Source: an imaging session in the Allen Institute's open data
# Inhibitory cells in the visual cortex of a mouse that ran past its task

This mouse was meant to lick for water whenever a flashing picture was replaced by another. It answered none of its 341 chances. Instead it ran almost without pause, covering about 1.5 km in the hour. That left an unusual view of the inhibitory cells of its visual cortex, with no earned rewards, hardly any licking and almost no rest to move them.

The cells were far from steady. Most of those near the surface were more active when the screen was empty than when it showed something. One picture out of eight was a striking exception: as it repeated, these cells usually wound up from flash to flash, on average most of the way to their empty-screen level. And the changes that the mouse never reported still reached between half and four-fifths of the cells, and often made the animal brake.

## The circuit and the experiment

Inhibitory neurons decide when, and on which part of the cell, the excitatory neurons of the cortex can be driven. Other work has sorted them into a few families. Parvalbumin cells inhibit cell bodies, and somatostatin cells inhibit dendrites. VIP cells, named for a peptide they make, mainly inhibit somatostatin cells and are inhibited by them in return. Layer 1, just under the surface, has further types of its own, which act on the uppermost dendrites.

In this four-month-old male, inhibitory cells of all families carried the calcium indicator jGCaMP8s, which brightens when a cell fires. Eight planes of primary visual cortex, each 400 µm wide and from 29 to 293 µm deep, were imaged about 9.5 times a second. They span layer 1 and layers 2/3, and held 527 cell bodies once 68 possible duplicates were set aside. The families cannot be told apart here, so any name attached to a group is a guess. Activity is given as percent fluorescence above a cell's baseline, and differences as percentage points.

A natural picture appeared for a quarter of a second, followed by half a second of grey. It typically came round twelve times in a series, seldom fewer than ten, before another of the eight replaced it. Occasionally a flash was skipped, 182 times in all. Five minutes of grey screen preceded and followed this hour, and a 30-second film then played ten times. The session belongs to a late stage of the protocol, in which the second set of pictures should no longer be new.

After five free drops of water at the start, the mouse received none, and it licked only 48 times in the hour. Whether it was sated or had learned that licking no longer paid is unknown. It was moving 99% of the time, at a median of 42 cm/s.

## Near the surface, most cells rise when the picture is missing

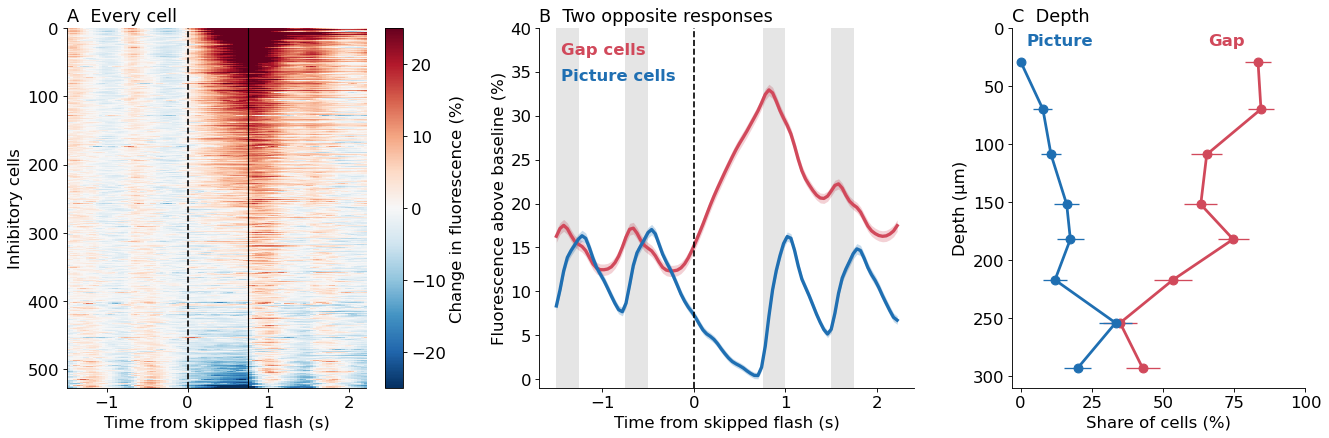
*A skipped flash (dashed line) divides the cells. In A, cells are ordered by half of the skipped flashes and shown for the other half; the solid line marks the picture's return. Grey bars in B are pictures.*

When a flash was skipped, 331 cells (63%) climbed above their usual course, by a median of 13 points. I will call them gap cells. Another 77 (15%), the picture cells, normally responded to each flash and sank when it failed to come. The remaining 119 did neither clearly. The two groups are the ends of a continuum, but a cell's place on it was very stable, correlating at 0.97 between the first and second halves of the session. Of the gap cells, 86% kept their response even when all the glow from surrounding fibres was subtracted. That glow itself rises in a gap, and with none subtracted fewer than half of picture cells sank clearly.

The mixture changed with depth. In the two top planes, in or near layer 1, 84% of cells were gap cells and 4% were picture cells. In the two deepest planes the shares were 39% and 26%, and the gap cells' rise was half as large. Deep cells were noisier, which exaggerates the loss of gap cells: among the least noisy cells their share fell only from 87% to 63%. Noise cannot easily explain the gain in picture cells. Within a plane, the two kinds were mixed without detectable clusters.

Gap cells did not wait for the flash to go missing. In every cycle they bottomed out about a quarter of a second after the picture vanished, and were already rising before the next was due. A picture cut the rise short within about 0.1 s. Without one, they carried on from 12% to 33%.

VIP cells are known to ramp like this between familiar pictures (Garrett and colleagues, 2020, eLife). They are also suppressed by high-contrast patterns, which drive somatostatin cells (Millman and colleagues, 2020, eLife). So gap cells probably include VIP cells recovering from inhibition, and picture cells probably include somatostatin and parvalbumin cells. But 84% of the top planes is too many for VIP cells alone, even allowing that active cells are easier to find. The types native to layer 1 very likely behave in the same way.

## One picture winds the population up

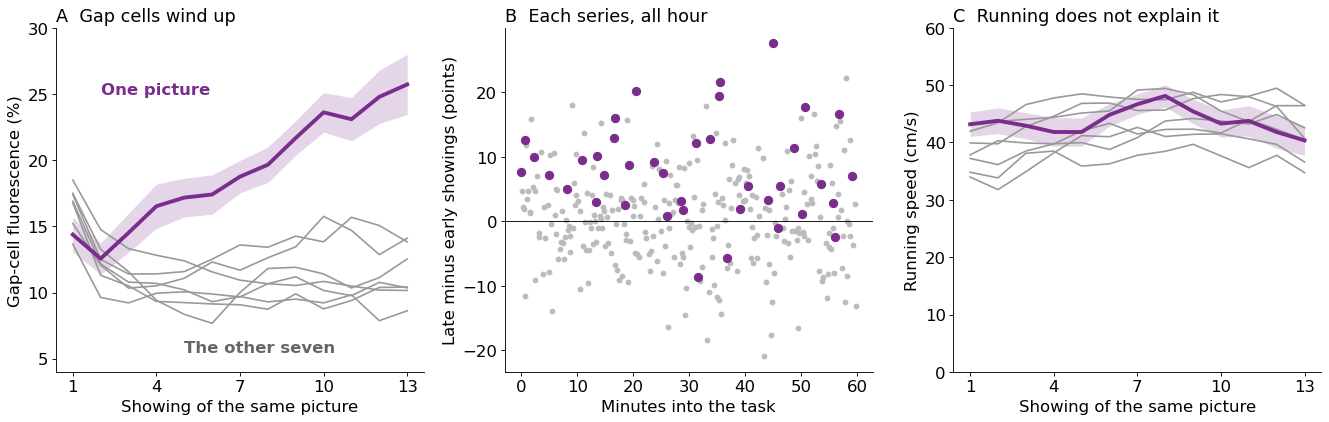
*Purple marks the exceptional picture. Each dot in B is one series of repeats, showing how far gap cells rose from showings 2–4 to showings 8–13.*

Repetition usually weakens a sensory response. Averaged over seven of the pictures, gap cells settled at once and stayed there, at 12% on the second showing and 11% on the tenth. With the eighth picture they stood at 13% on the second showing and 24% on the tenth, six seconds later. In the 11 series that ran beyond the thirteenth, they went little higher, averaging 26%.

They rose in 35 of the 39 series of that picture that could be measured. The average gain from early to late showings was 7.9 points, against 0.4 for the other pictures together. Two of those produced weaker climbs of about 3 points, and three produced slight declines. In 5,000 random reassignments of pictures to series, no picture ever reached so large a gain. It was present from the start and did not wear off, measuring 8.7, 7.4 and 7.8 points in successive thirds of the hour.

The wind-up was widespread. It lifted 283 of the 527 cells and lowered 26. It reached 60% of gap cells and also 34% of picture cells, and it was about twice as large in the upper 182 µm as below. Late in a series, 58% of gap cells were more active for this picture than for any other, where an even split would give one in eight. Once the picture was replaced, the excess halved within about two flashes and was nearly gone in five seconds.

Running does not account for it. The gain in a series was unrelated to the accompanying change in speed (correlation −0.02), and allowing for speed left it at 7.9 points. Nor did it leak in from surrounding fibres, since it was three times larger in the cell bodies than around them.

Slow growth of this kind has a precedent. During ten seconds of high-contrast stimulation, VIP and parvalbumin cells grow more responsive while most somatostatin cells fade (Heintz and colleagues, 2022, Nature Communications). That suggests that gap cells escape as the cells inhibiting them tire. Here picture cells gained 1.4 points on average during the wind-up, but one in five did fade, by about 6 points. Fading alone seems insufficient, though: the picture under which the group faded most, by 4 points, produced no wind-up at all.

A second possibility is that this picture slowly raised arousal, or changed the pupil, without changing running. The cells that wound up most were largely those most caught up in the slow, shared fluctuation described below (correlation 0.64). My guess is that the picture gradually recruits the same broad input that produces that fluctuation. Neither the pupil nor the pictures themselves were available to me, so what makes this one special remains open.

## The response to a gap is the start of a lasting state

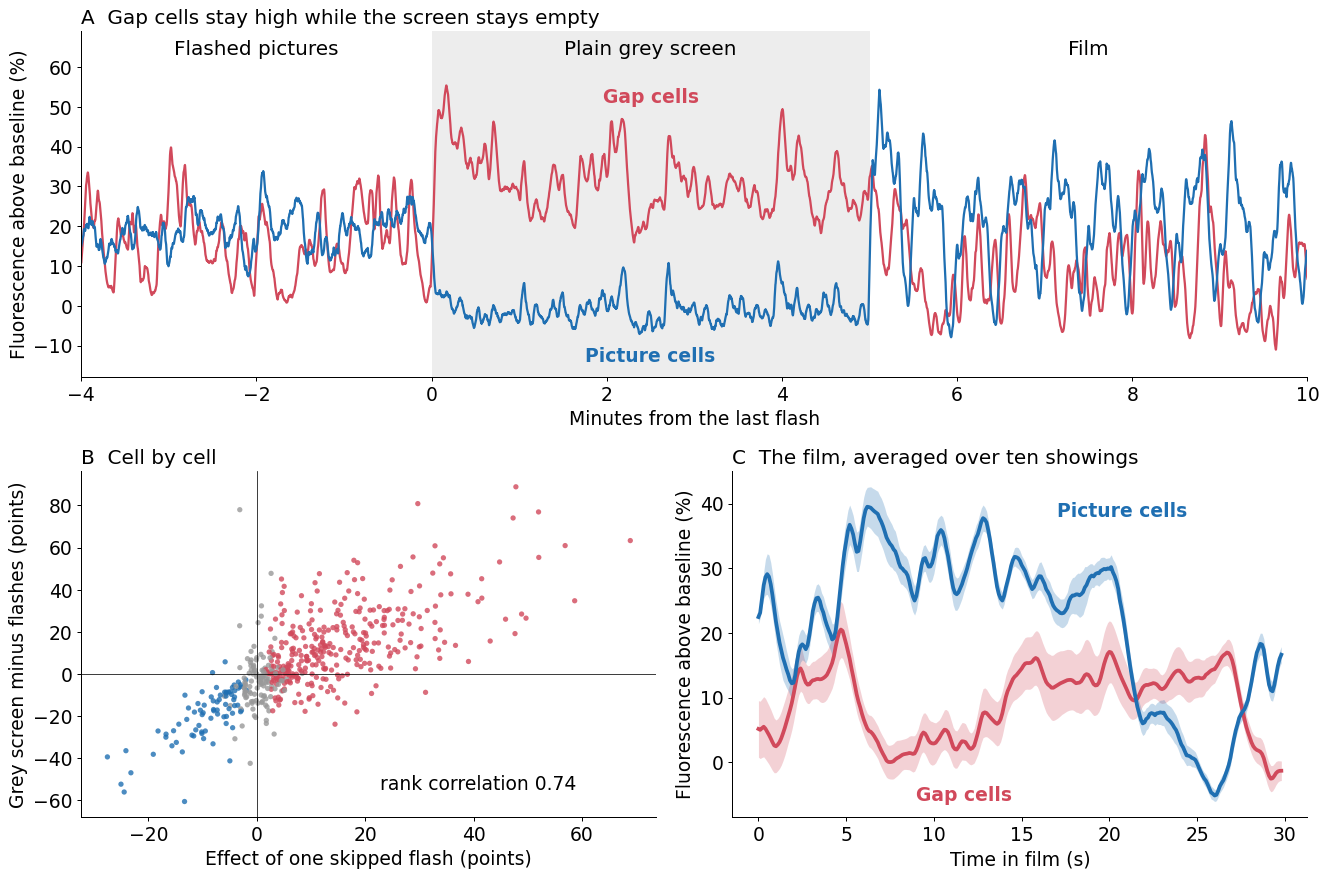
*The two groups, defined only by skipped flashes, during the end of the task, the grey screen and the film. Grey dots in B are unclassified cells.*

A cell that fires when an expected picture fails to appear looks like a detector of surprise. If that were all, it should fall quiet once pictures are no longer expected. When the flashes ended for good, gap cells rose from their recent average of 16% to 48% at around ten seconds. They then sagged, but still stood at 30% in the fifth minute of grey. Picture cells fell from 19% to about baseline and stayed there. The mouse kept running, at 39 cm/s against 45 before.

Cell by cell, the effect of one skipped flash predicted the effect of five minutes of grey, with a rank correlation of 0.74. It also predicted the effect of the opening grey period, before any picture had been shown that day (0.65). Gap cells were bright throughout that period too, and dropped by about 14 points when the first pictures arrived. The film pushed them down to 9%, whether the mouse ran slowly or fast, and restored picture cells to 21%.

The gap response therefore looks mostly like a return towards the level these cells hold, in a running mouse, when there is nothing to see. Its size did not depend on how many repeats had preceded it (correlation −0.01). Electrical recordings in the same task led to a similar conclusion, that visual cortex ramps on through an omission without marking its moment (Nitzan and Buzsáki, 2025, Science Advances). Some room remains for expectation here. Gap cells overshot when the flashes stopped, and their response to a skipped flash grew from 15 to 19 points between the first and last quarters of the hour. Slow adaptation could produce both.

## Changes reach the cells and the legs, but not the tongue

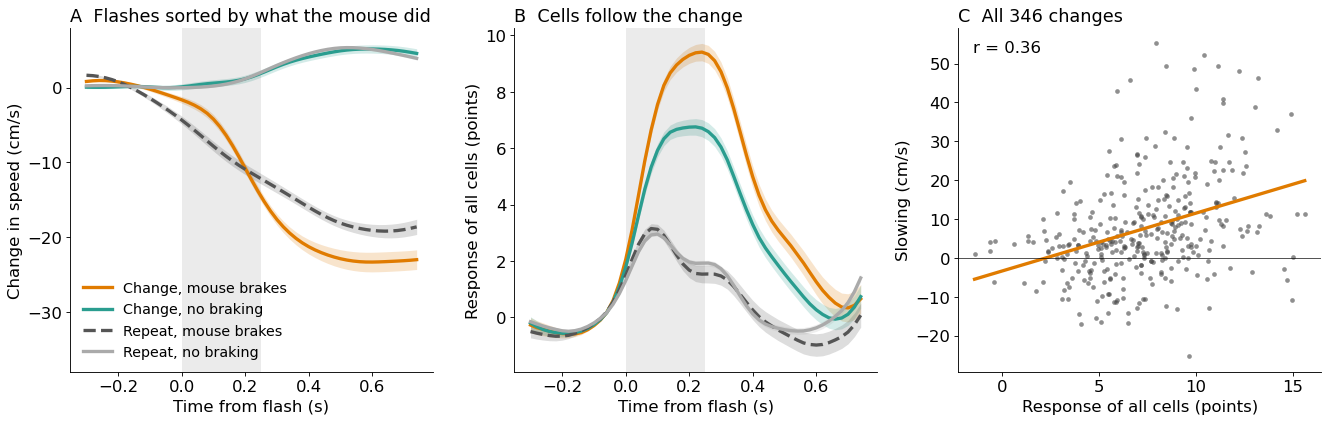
*Braking means slowing by more than 10 cm/s; no braking means slowing by less than 2 cm/s or speeding up. The grey bar is the picture. C includes five freely rewarded changes.*

A change of picture reached both groups. It evoked a larger response than a late repeat in 410 cells (78%), including 75% of gap cells and 82% of picture cells, and a smaller one in almost none. Half of all cells still showed this when the surrounding glow was entirely subtracted. The population's response was about three times its usual size, 7.3 points against 2.2. From single flashes it had not been trained on, a simple readout of the cells caught 87% of changes while mistaking 5% of repeats.

Yet even a new picture held gap cells down. Only about a third briefly outran their rise in a gap, and after half a second the group lay 15 points below that course.

The mouse registered changes too. It slowed by 7.5 cm/s on average, braking after 34% of changes but only 9% of comparable repeats. Skipped flashes caused no slowing on average, despite their large effect on gap cells. Braking depended on the incoming picture, ranging from under 3 to nearly 16 cm/s.

The cells were not simply reporting the movement. Their extra response reached half its height at about 80 ms, and the slowing at about 220 ms. They responded strongly to changes that the mouse ran straight through (6.4 points), and gave only their ordinary response when it happened to brake at a repeat (2.1 points).

Still, larger responses did go with harder braking. The correlation was 0.36, and 0.32 after allowing for the pictures involved, prior running and time in the session. A weaker link (0.18) was already present in the first 135 ms, and there was none just before the flash. Over the hour, however, cells and behaviour parted. Braking faded from 13 cm/s in the first quarter to 4.5 in the last, while the cells' extra response barely moved, from 5.5 to 5.0 points.

The likely source of the change response is a fresh set of excitatory inputs, not yet adapted, although in many gap cells delayed suppression would look the same. Braking could be an orienting reflex or a remnant of the trained habit of stopping to lick. Either way, its fading probably arose elsewhere, and the missing licks cannot be blamed on a failure of this cortex to register the change.

## Left to themselves, the two groups mostly move together

If gap cells and picture cells were simply two ends of a seesaw, one should dip whenever the other rose by chance. As groups, they did the opposite. With the average effects of pictures and running removed, their fluctuations correlated at +0.42, or about +0.2 under the harshest correction for shared glow. The value was +0.65 on the closing grey screen and +0.32 on the opening one.

A quarter of picture cells did behave like a seesaw, dipping when gap cells rose (correlation about −0.4, weaker with less glow subtracted). They included nearly all the picture cells that faded during the wind-up. My guess is that they are somatostatin cells.

One slow fluctuation, with a time scale of about four seconds, carried 95% of cells in the same direction. It accounted for a fifth of their leftover variation during the task, and a similar one accounted for 17% on the grey screen. Pairs that fluctuated together during the task also did so with no stimulus. The two patterns of pairings correlated at 0.60, as closely as the two grey periods matched each other (0.57).

Coupling was strongest among gap cells, averaging 0.21 per pair, against 0.10 among picture cells and 0.07 between the groups. It weakened only gently with distance. For cells in different planes it fell from 0.18 at 20–50 µm of sideways separation to 0.12 beyond 300 µm. Vertical distance mattered little in the upper 182 µm, where coupling was 0.20 between neighbouring planes and 0.17 across more than 100 µm. The noisier cells below were weakly coupled even to one another (0.09).

Running is known to raise activity in all three main inhibitory families during visual stimulation (Pakan and colleagues, 2016, eLife). In this mouse, which hardly ever stopped, speed explained 1–2% of the typical cell's variation and barely tracked the shared fluctuation (correlation 0.05). So a large common signal persists within continuous running. A neuromodulator such as acetylcholine, or feedback arriving in layer 1, would fit its reach and slowness, but that is conjecture, and slow optical changes may contribute.

## The code is dense, yet specific

These cells did not signal with rare bursts against silence. Only seven had strongly skewed activity of that kind. In the 205 cells with the clearest signals, large transients came about three times a minute, typically 56 points high and 1.7 s wide. They are probably episodes of raised firing.

The typical picture cell responded to all eight pictures. Its sparseness was 0.15, on a scale where 0 means equal responses to everything and 1 means a response to one picture only. The way the group was defined favours such broad cells. Still, their preferences were so dependable that the 77 together identified a repeating picture on more than 99% of held-out flashes. Even gap cells, which pictures mostly hold down, identified it on 96%. The pattern lingered through the grey between repeats; from a first flash alone, the scores were 88% and 82%.

Gap cells were likewise more dependable together than alone. The typical one rose clearly above its ordinary range on only 29% of skipped flashes, a figure that measurement noise lowers. Their average did so on 91%. Broad tuning is what one expects if each inhibitory cell pools many excitatory neighbours, and slightly uneven pooling would be enough to preserve the picture's identity.

## What this session suggests

In this one mouse, inhibition in upper visual cortex followed three things on three time scales. A change of picture lifted half or more of the cells within a fraction of a second. The presence or absence of a picture shifted activity between a superficial majority and a deeper minority, within a second and for as long as minutes. And over several seconds a shared influence moved most cells of both groups together, which one picture may have been able to engage. The first two agree with other work and needed no task performance. The wind-up is solid within this hour, but whether it belongs to the picture, to this patch of cortex or to this animal's history would take other mice to decide.

